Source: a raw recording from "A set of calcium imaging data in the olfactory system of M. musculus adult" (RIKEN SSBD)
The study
In vivo two-photon GCaMP imaging of the adult mouse olfactory system (sensory neurons, their axon terminals in glomeruli, and mitral/tufted cells), comparing activity during nasal airflow and during odors at several dilutions.

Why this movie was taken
It is one trial of a concentration series with benzaldehyde and valeraldehyde. The mouse is alive and tracheotomized, with artificial sniffing at one cycle per 0.6 s (inferred). GCaMP3 (brighter when calcium rises) is in mitral/tufted cells; that these are their dendrites in glomeruli is inferred. Odor: benzaldehyde 1:300, read from the file label. Stimulus times are not recorded; onset near 55 s is inferred from sampled trials of the series, and the end is unknown. Both panels show the same 509 x 24 µm strip (0.66 µm per pixel). Top: gray fluorescence, lightly smoothed. Bottom: dF/F against the 48-53 s mean, 4 µm blur: black no change, red +30%, yellow +80%, white +150% or more, blue -25%, cyan -50%. 207 frames, 0.106 s apart, each a mean of 3 scans, cover 48.0-69.8 s of a 73 s recording. Detector offset is not subtracted, and there is no motion or bleaching correction. Nobody chose this trial for what it shows; it may be uneventful.

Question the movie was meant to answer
Does calcium in the strip change around the presumed odor period, and if so where, when and in which direction?

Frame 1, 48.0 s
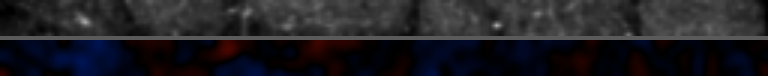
The strip most likely crosses several glomeruli of the olfactory bulb, where mitral and tufted cells spread their apical dendritic tufts to receive input from sensory axons. GCaMP3 fills patches of fine-textured neuropil roughly 70-145 µm across, the right scale for mouse glomeruli, and the darker gaps between them probably hold unlabelled periglomerular cells or vessels. The few small bright spots may be thicker dendrites or cells with high resting fluorescence.

From other work, each glomerulus collects axons from sensory neurons expressing one odorant receptor. Their glutamate depolarizes the tufts, and calcium enters through NMDA receptors, voltage-gated channels and back-propagating spikes, while periglomerular and short-axon cells can inhibit the same tufts. Airflow alone can also drive some sensory neurons, so artificial sniffing may already impose a rhythm before odor arrives. Benzaldehyde will test which glomeruli are excited, which are suppressed, and how that adds to the airflow drive.

Now, about 7 s before the presumed onset, the tufts sit near their resting calcium. The changes against baseline are small and mostly patchy; the largest shared one is a shallow dip of about 5% across the dim patch around the bright spot at one end. These could be spontaneous or sniff-locked activity, photon noise or slight brain movement; one frame cannot separate them.

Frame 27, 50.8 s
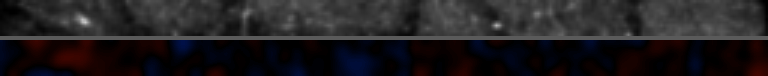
The tufts stay at resting calcium, with no lasting rise or fall in any glomerulus, as expected if benzaldehyde has not yet arrived. The resting neuropil looks the same in each patch, and the bright spots hold their place, so large lateral brain movement is unlikely.

The exception is the dim patch around the bright spot at one end. Its signal swings together across most of its roughly 80 µm, by about 5-10% either way, with highs near 48.3, 49.5, 50.1 and 50.7 s and lows near 48.7, 49.3 and 49.9 s. These times lie on a 0.6 s grid, with one weak beat near 49.0 s, so the swing follows the artificial sniff. The other glomeruli carry only a ripple of 1-2%.

Airflow could drive this glomerulus's sensory axons, since they respond to air pressure as well as odor (PMC8007577), and its tufts would then follow each sniff. But in so dim a patch, slight focal movement tied to the same airflow could mimic it. Either way, an odor response there must outlast and exceed this swing.

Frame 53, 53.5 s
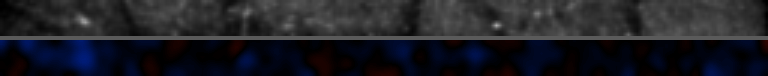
The tufts still show no lasting calcium change about 1.5 s before the presumed odor onset. In the large glomeruli, weak rises and dips reverse within about half a second, including a brief dip in the far end patch near 52.1 s.

The dim patch around the bright spot keeps its 0.6 s beat, with highs near 51.3, 51.9, 52.6 and 53.2 s and lows about half a cycle away, the latest at 53.5 s. Airflow is a plausible driver, through mechanically sensitive sensory axons that excite these tufts on each sniff. However, the bright spot dims in the lows and brightens in the highs by about 10% while barely shifting sideways, so a rhythmic change of focus tied to each sniff would look the same. The present dip is thus one phase of that swing, not inhibition by odor.

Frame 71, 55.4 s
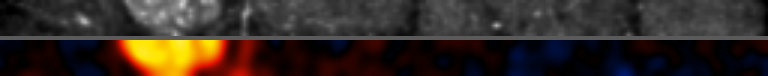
One glomerulus next to the dim patch has switched on strongly, near the expected arrival of benzaldehyde. Calcium in its mitral/tufted tufts is near rest until 55.2 s, starts up at 55.3 s, and by 55.4 s GCaMP3 has risen roughly 75-85% across about 70 µm, with a rounded, sharp border. So fast a rise suggests that sensory axons carrying one benzaldehyde-sensitive receptor are releasing glutamate together, probably on the first odor-laden sniff, and that the tufts answer as a unit. Weak rises of about 5% here near 54.5 and 55.0 s had vanished in between and by 55.2 s, and are no larger than the ripple before, so they were not the start.

The thin process just beyond the border rises weakly, perhaps a dendrite joining these tufts or light spilling from them. The other glomeruli show only the usual flicker, with no clear excitation or lateral inhibition yet.

The dim patch keeps its sniff rhythm through this interval, with highs near 53.7, 54.3 and 54.9 s, although its lows at 54.0 and 54.7 s are somewhat deeper. Its beat therefore does not change as the odor response begins next door.

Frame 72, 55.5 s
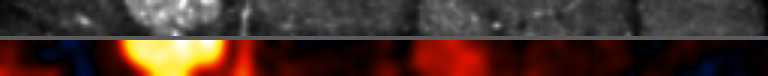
A second glomerulus is now joining the response, about 190 µm from the first. Its mitral/tufted tufts were near rest at 55.4 s, but one frame (0.1 s) later GCaMP3 is up roughly 20-25% across about 50 µm. The first glomerulus is still climbing, to about 100-140%, within the same border. The later start could mean that the second group's axons carry a less sensitive receptor, or simply that they fire later in each sniff. The same lag of about 0.2-0.3 s appears in this strip at 1:900 and 1:2700 benzaldehyde, where the second glomerulus still responds strongly, so timing within the sniff is at least as likely. One frame here cannot exclude a brief event.

The rise stops near the small bright spot, while the neuropil beyond stays close to baseline. The largest patch, which I first took as one glomerulus of about 145 µm, is therefore probably two.

The thin process beside the first glomerulus is up about 25-35%, with its own peak beyond a weaker gap, which favours calcium in a dendrite over spilled light. No glomerulus shows clear suppression.

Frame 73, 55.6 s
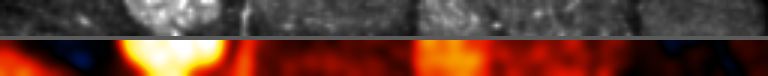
The benzaldehyde response is now recruiting more glomeruli, each at its own strength. The second glomerulus's tufts have climbed to roughly 50-60% within the same 50 µm, so its start was no single-frame flicker. The first has reached about 150% in its core.

The neuropil beyond the small bright spot, quiet one frame ago, is up about 20-30% across some 90 µm. The step at the shared border remains, which supports two glomeruli. The patch between the two responders rises more weakly, by about 10-20%. These late, shallow rises could mean weaker receptor activation, excitation spreading between glomeruli, or out-of-focus light. The far end patch stays near baseline, which argues against a brightness change across the whole strip.

At the other end, the outermost tissue reaches about 40-50% beside a persistent dip near the dim patch's bright spot. That patch may therefore include the edge of another responding glomerulus, though its earlier swings call for caution.

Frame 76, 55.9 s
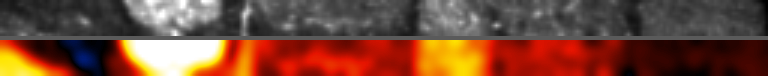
The benzaldehyde response is still building, but the glomeruli now follow different time courses. The first glomerulus approaches or exceeds 150% across nearly all its tufts within an unchanged border. The second reaches about 65% by 55.7 s, slips to about 55% and regains 65%, while its neighbour beyond the small bright spot peaks near 30-35% at 55.7 s and has already eased to about 25%. Both thus crest once and pause, as expected if one sniff delivered a single volley of glutamate.

The patch between the two responders lags, rising from 10-20% to about 25%, mostly by 55.9 s. Its rise is not concentrated against either responder, so spilled light alone is unlikely; weaker sensory input or slower excitation through local circuits is more probable.

The outermost tissue at the other end climbs steadily to about 80%, outlasting and exceeding its earlier swings. It is probably the edge of another benzaldehyde-responsive glomerulus, separate from most of the dim patch. The dip of about 10% around the bright spot persists although the rest of the dim patch has turned slightly positive; lateral inhibition is possible, but it resembles the pre-odor lows, so focal movement remains plausible. The far end patch rises only marginally.

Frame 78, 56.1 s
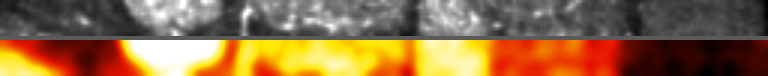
A second wave of excitation is sweeping the glomeruli, about 0.6 s after the first glomerulus switched on, which fits a second odor-laden sniff adding to calcium left by the first. The patch between the two responders changes most: across about 105 µm, its mitral/tufted tufts climb from about 25% to roughly 55% at 56.0 s and 80-100% at 56.1 s. Such a fast rise up to its own borders makes direct sensory input more likely than the slow local spread I considered earlier, perhaps with the first sniff priming tufts that the second drives past spike threshold.

The second glomerulus leaves its pause for about 115-125%, and its neighbour beyond the small bright spot follows one frame later, reaching 40-50%. The first is beyond the display's range, so any further step there is hidden. The far end patch stays near baseline, so the wave remains glomerulus-specific.

The dim patch joins in. It averages about 25%, more on the side facing the outermost tissue, which exceeds its pre-odor swing of 5-10%, and even its bright spot has gone from a dip to a rise. Some of its tufts are therefore probably excited too, or receive light from the bright tissue beside them; sustained lateral inhibition there is now unlikely.

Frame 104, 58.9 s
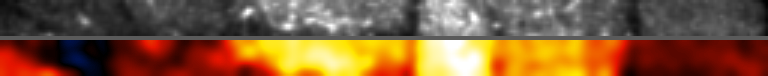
The first glomerulus, the earliest and strongest responder, is switching off while its neighbours stay excited. Its tufts stay near the display limit until 56.6 s, fall to about 55% by 57.5 s and reach only 15-20% by 58.9 s, within the same border. The fall comes in sniff-sized steps, with brief shoulders near 57.1 and 57.7 s, so the drive probably fails over a few sniffs. In this strip at 1:2700 benzaldehyde the same glomerulus stays excited to about 61 s, so its early stop depends on dose. That fits adaptation or depolarization block of strongly driven sensory neurons; glutamate input to mitral/tufted cells also adapts more at higher concentrations in many glomeruli (PMC8059884). Inhibition remains an alternative.

Benzaldehyde is evidently still arriving with each sniff. The middle patch swings between about 80% and 120%, cresting near 56.8, 57.4, 58.0 and 58.6 s. The neuropil beyond the small bright spot swings between about 55% and 90%, cresting near 57.0, 57.5, 58.2 and 58.8 s, about 0.17 s after the middle patch. The two glomeruli thus fire at different sniff phases. The second glomerulus holds near 140% with little pulsing, perhaps because its calcium or indicator is close to its ceiling.

The dim patch peaks at about 33% near 56.3 s and sinks back to its usual swing. The outermost tissue fades from about 100% to 30%. The far end patch rises only 10-20%.

The thin process seems to be two elements: a stalk that rose ahead of the middle patch and fades by 58.9 s, and a bright tip that stays lit and pulses with the middle patch.

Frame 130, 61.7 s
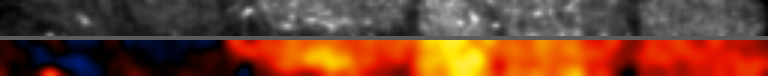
The strong benzaldehyde response now collapses, after several more sniffs in which each volley was still visible. The middle patch keeps cresting at about 110-120% every 0.6 s, at 59.2, 59.8, 60.4 and 61.0 s, with troughs near 75-80%. The next crest, at 61.4 s, reaches less than 80%, and by 61.7 s its tufts are down to about 45%. The second glomerulus declines more gradually, from about 130% to 75%. The sudden loss of a regular pulse suggests that odor delivery ended near 61 s; other trials of this strip also drop at about 61-61.5 s, although the stimulus times are not recorded.

A weak, late response builds in the far end patch, in pulses. Its crests grow from about 25% at 59.3 s to 30-35% at 61.1 and 61.7 s, with troughs near 13-20% between. Its crests fall together with those of the neuropil beyond the small bright spot, whose own crests shrink from about 80% to 50%, and both lag the middle patch by almost 0.2 s. Recruitment of weakly driven axons by repeated sniffs, or release from inhibition, could explain the far patch's build-up.

The first glomerulus returns to baseline, with patches slightly below; after-inhibition, bleaching or focal drift could each contribute.

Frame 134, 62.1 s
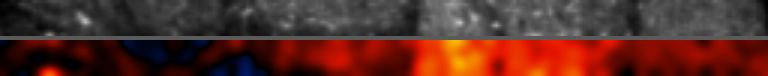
Excitation is now falling together in all the glomeruli that were still active. Averaged over each glomerulus, the middle patch's tufts fall steadily from about 45% to 15%, and its edge, including the bright tip of the thin process, is nearly back to baseline. The second glomerulus holds near 80% through 61.9 s, then drops to roughly 50% by 62.1 s. Its neighbour beyond the small bright spot eases from about 50% to 35%, and the far end patch from 30-35% to 15%.

The sharper joint drop after 61.9 s begins within half a sniff cycle of the last crest, so part of it is probably the trough between sniffs, when sensory axons release less glutamate. Clearing odor would also lower every glomerulus at once; only a rebound on the next sniff, or its absence, can separate the two.

The first glomerulus stays near baseline and the dim patch is on the upswing of its own rhythm, arguing against dimming of the whole strip.

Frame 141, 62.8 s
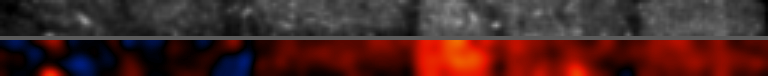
Sniff-locked input still reaches the glomeruli, but each pulse now adds to a falling response. The second glomerulus's mitral/tufted tufts rebound from about 40-45% to 60-65% at 62.4 s, then fall to about 35% by 62.7-62.8 s. The middle patch rises with them, from about 13% to 23%, then drops to 10%. The neighbour beyond the small bright spot holds near 35% through this pulse and then falls to 18%, and the far end patch crests weakly near 18%, so the volley is shared, riding on a steep decay in the weaker patches. The earlier joint drop was therefore partly a trough.

Before odor the second glomerulus and middle patch rippled by only 1-2% with the sniff, so residual benzaldehyde, perhaps clearing from the nose, is more likely than airflow alone to drive these pulses. The dim patch dips as the pulse peaks, and its bright spot dims too. Its swing is no larger than before odor, so it probably reflects the same steady focal movement or airflow rhythm, and movement of that size is too small to make the second glomerulus's pulse.

A dip of about 5-10% persists between the first glomerulus and the thin process; inhibition and drift both remain possible.

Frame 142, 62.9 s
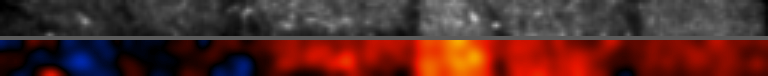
Another sniff-locked pulse of input is arriving, so the tufts are still being driven as the response decays. Within one frame, GCaMP3 in the second glomerulus climbs from about 36% to 48%, and the middle patch rises from 10% to about 20% across most of its width. This begins about 0.5 s after the 62.4 s peak, continuing the train of crests spaced by the 0.6 s sniff. So fast a joint rise fits sensory axons releasing glutamate together.

The neighbour beyond the small bright spot rises in the same frame, from about 18% to 24%, now clearly above its decay. The far end patch barely changes.

The first glomerulus stays near baseline although its neighbours are driven, so odor clearance alone is unlikely to explain its silence; lasting adaptation or inhibition is more probable. The dips around it and in the dim patch persist, still ambiguous.

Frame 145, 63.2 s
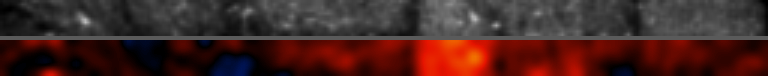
The latest sniff-locked pulse has peaked and is already fading, as expected if sensory axons release glutamate only during part of each cycle. The second glomerulus's tufts peak at about 55% at 63.0 s, roughly 0.6 s after their 62.4 s peak, then drop to about 35% by 63.2 s. The middle patch falls from about 20% to 14%, and the neighbour beyond the small bright spot from about 26% to 14-20%. All three crest within one frame of each other, so no glomerulus clearly leads this volley. That differs from the odor period, when the neighbour's crests came about 0.17 s after the middle patch's: as the drive weakens, their sniff phases have converged.

The dim patch does the opposite, dipping at the peak and recovering to baseline or slightly above as the pulse fades. Its bright spot also brightens. This patch has kept the same beat and size of swing since before odor, so sniff-linked focal movement, or a constant airflow rhythm, looks likelier than inhibition. The dip beside the thin process persists through both phases, so it is not part of this rhythm. The first glomerulus remains near baseline.

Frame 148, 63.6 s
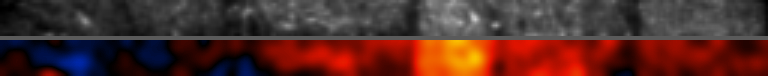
Another sniff-locked volley is driving the tufts, continuing the crests near 0.6 s spacing (61.8, 62.4, 63.0 and now 63.6 s). The second glomerulus, down to about 33% at 63.4 s, edges up at 63.5 s and reaches about 55% by 63.6 s. This peak matches the last one, supporting a slowly fading residual drive rather than rapid odor clearance.

The neighbour beyond the small bright spot rises from about 14% to 24% and the middle patch from 8% to 17% in the same sniff. The neighbour starts a little sooner in this cycle, but the crests coincide within one frame, so a real lead of its sensory axons is not resolved. The far end patch rises only slightly.

The first glomerulus still does not follow. The dim patch dips about 5%, and its bright spot about 10%, in its usual rhythm, which fits sniff-linked focal movement, though phasic inhibition remains possible.

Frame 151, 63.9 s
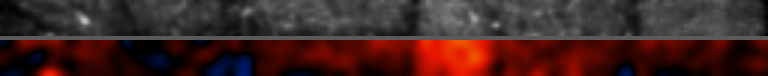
The tufts are between volleys again: calcium clears as sensory axons pause, so this pulse decays like the last. The second glomerulus's mitral/tufted tufts hold near 54% at 63.7 s, then fall to about 42% at 63.8 s and 32% by 63.9 s. The middle patch declines from about 17% to 9%, and the neighbour beyond the small bright spot from about 24% to 12%, over the same three frames. All reach troughs close to or slightly below the previous ones, so the residual drive is still fading only slowly, and the three glomeruli share one sniff phase as far as this sampling can tell. The far end patch eases to about 6-8%.

The dim patch is low at 63.6-63.7 s and then swings above baseline as its bright spot brightens, still favouring focal movement or a steady airflow rhythm. The first glomerulus stays silent, and the dip beside the thin process persists.

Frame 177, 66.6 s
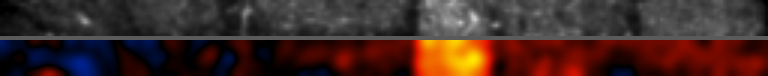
The second glomerulus is no longer losing its drive, while the middle patch has nearly switched off. Second-glomerulus tufts pulse on every sniff, cresting at about 50% near 64.2 and 64.8 s and at about 60% near 65.4, 66.0 and 66.6 s, with troughs of 30-36% between. Their cycle average settles near 40-50%, so I should correct my view that residual drive there is slowly fading. The middle patch's crests instead shrink from about 16% at 64.2 s to 7-11%, with troughs back near baseline.

Probably a trace of benzaldehyde still binds the second glomerulus's receptor but no longer drives the middle patch much; local inhibition of the middle patch is an alternative. In other trials of this strip the second glomerulus responds strongly even at 1:2700 and the middle patch only weakly, which supports a difference in sensitivity.

The neighbour and far end patch crest with the second glomerulus, at about 12-18%, so all share the sniff's timing. The first glomerulus stays silent. The dim patch dips when the others crest, as its unchanged rhythm requires.

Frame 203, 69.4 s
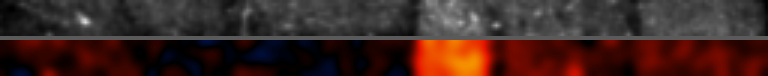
The second glomerulus is still being driven about 14 s after its response began, while the first glomerulus and middle patch are back near resting calcium. Its mitral/tufted tufts crest at about 55-65% near 67.2, 67.8, 68.4 and 69.0 s, fall to 30-37% between, and at 69.4 s are climbing again through about 46%. The signal is thus a sustained plateau plus a pulse on every sniff. Lingering benzaldehyde at a sensitive receptor, or self-sustaining excitation among the tufts, could hold the plateau.

The neighbour and far end patch follow weakly, between about 5% and 18%. The thin process beside the first glomerulus has begun to pulse too, by about 10-15% at 67.2, 67.8, 68.4 and 69.0 s, although the middle patch hardly moves. It therefore probably belongs to tufts with their own residual or airflow drive, with focal movement an alternative.

The dim patch moves oppositely, with its bright spot dim at those crests, in the same rhythm as before odor. Movement may contribute to the smallest pulses, but the second glomerulus's pulse is about ten times its pre-odor ripple, so movement can hardly explain it.

Calcium therefore rose in several glomeruli near the presumed onset, each with its own duration; no suppression is convincing.

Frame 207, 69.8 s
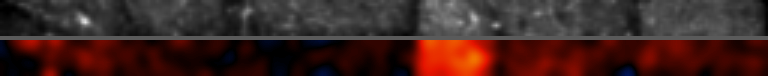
The second glomerulus is still locked to the sniff as the movie ends. GCaMP3 in its mitral/tufted tufts rises from about 46% at 69.4 s to 57-58% at 69.5-69.6 s, one 0.6 s cycle after the 69.0 s high, then falls to about 37% by 69.8 s. Each volley from the sensory axons thus still rides on a raised plateau, with lingering benzaldehyde or sustained local excitation both possible. The neighbour follows weakly, from about 12% to 21% and back, while the middle patch stays near rest.

The first glomerulus also rises, to about 10% at 69.6-69.7 s, before easing to 5%. This is larger than its ripple of the last few seconds. If real, it weakens my description of it as silent, and its tufts may be recovering weak sniff drive; one cycle cannot show this. The dim patch beside it dips at the same time, as it has on every sniff, and then swings above baseline by 69.8 s, so movement could contribute and lasting inhibition is unlikely there.

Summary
Each olfactory bulb glomerulus pools axons from sensory neurons sharing one receptor. Their glutamate excites mitral/tufted dendritic tufts, where GCaMP3 reports calcium. From 48 to 55.2 s the large glomeruli stayed near rest, and only the dim patch at one end swung, by 5-10% on each 0.6 s sniff. At 55.3-55.4 s the first glomerulus switched on. The second followed at 55.5 s, its neighbour and the middle patch by 55.6 s, and near 56.1 s, one sniff later, most rose again.

The responses then diverged. The first glomerulus peaked near 150% but fell to 15-20% by 58.9 s. The middle patch pulsed between about 75% and 120% on every sniff until 61.0 s, then collapsed. The second glomerulus's neighbour also pulsed, about 0.17 s later than the middle patch. The far end patch built up in pulses to only 30-35% near 61-61.7 s. The second glomerulus held near 140%, then settled into sniff-locked pulses between about 30% and 63% that lasted to 69.8 s.

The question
The movie answers this partly. Calcium clearly rises near the presumed onset: baseline persists through 55.2 s, and the first glomerulus is active at 55.4 s. Frames at 55.5-56.1 s show recruitment of the second glomerulus, its neighbour, the middle patch and the outermost tissue, and a brief rise in the dim patch. Frames at 58.9, 61.7 and 69.8 s show their different durations. The sharp glomerular borders and strong rises make movement an unlikely main cause. The collapse after 61.0 s, matched at about 61-61.5 s in other trials of this strip, suggests that odor ended near 61 s.

The dominant direction is upward. Dips near the dim patch and thin process are shallow, and the dim patch dipped just as much before odor, so suppression is unproven. Without recorded stimulus times or an odor-free control, neither benzaldehyde as the cause nor true off-responses can be established.

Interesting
1. The earliest, strongest responder stops first, falling below 20% by 58.9 s while its neighbours stay active. This depends on dose: single trials fall to half by about 57.2 s at 1:100, 57.5 s here and 57.7 s at 1:900, but only at 61.1 s at 1:2700. Adaptation or depolarization block of its sensory neurons, or inhibition, could explain it; glutamate input to these cells often adapts more at higher concentration (PMC8059884). The early fall is very secure; the mechanism is unknown. Image axon terminals and tufts together across dilutions, with and without GABA receptor blockers.

2. The second glomerulus stays raised for 14 s, to 69.8 s. Lingering odor at a sensitive receptor or sustained tuft excitation could hold it there. It also outlasts the drop near 61 s at 1:900 and 1:2700, but at 1:100 it stops early. The persistence is secure; the cause is open. Measure odor at the nose, record longer, and silence sensory input after odor ends.

3. Glomeruli fire at different sniff phases during odor. The middle patch crests about 0.17 s before the neighbour and far end patch from 56.8 to 61 s, and a similar lead appears at 1:100. After about 62 s all crest together within one frame. Stronger drive may advance firing within the sniff. The rhythm and the phase difference are secure, because the pulses are about ten or more times the pre-odor ripple; the cause is open. Record airflow, vary its rate and the concentration, and add a calcium-insensitive marker to settle the dim patch, whose swing never changed its beat and may be focal movement or airflow drive.

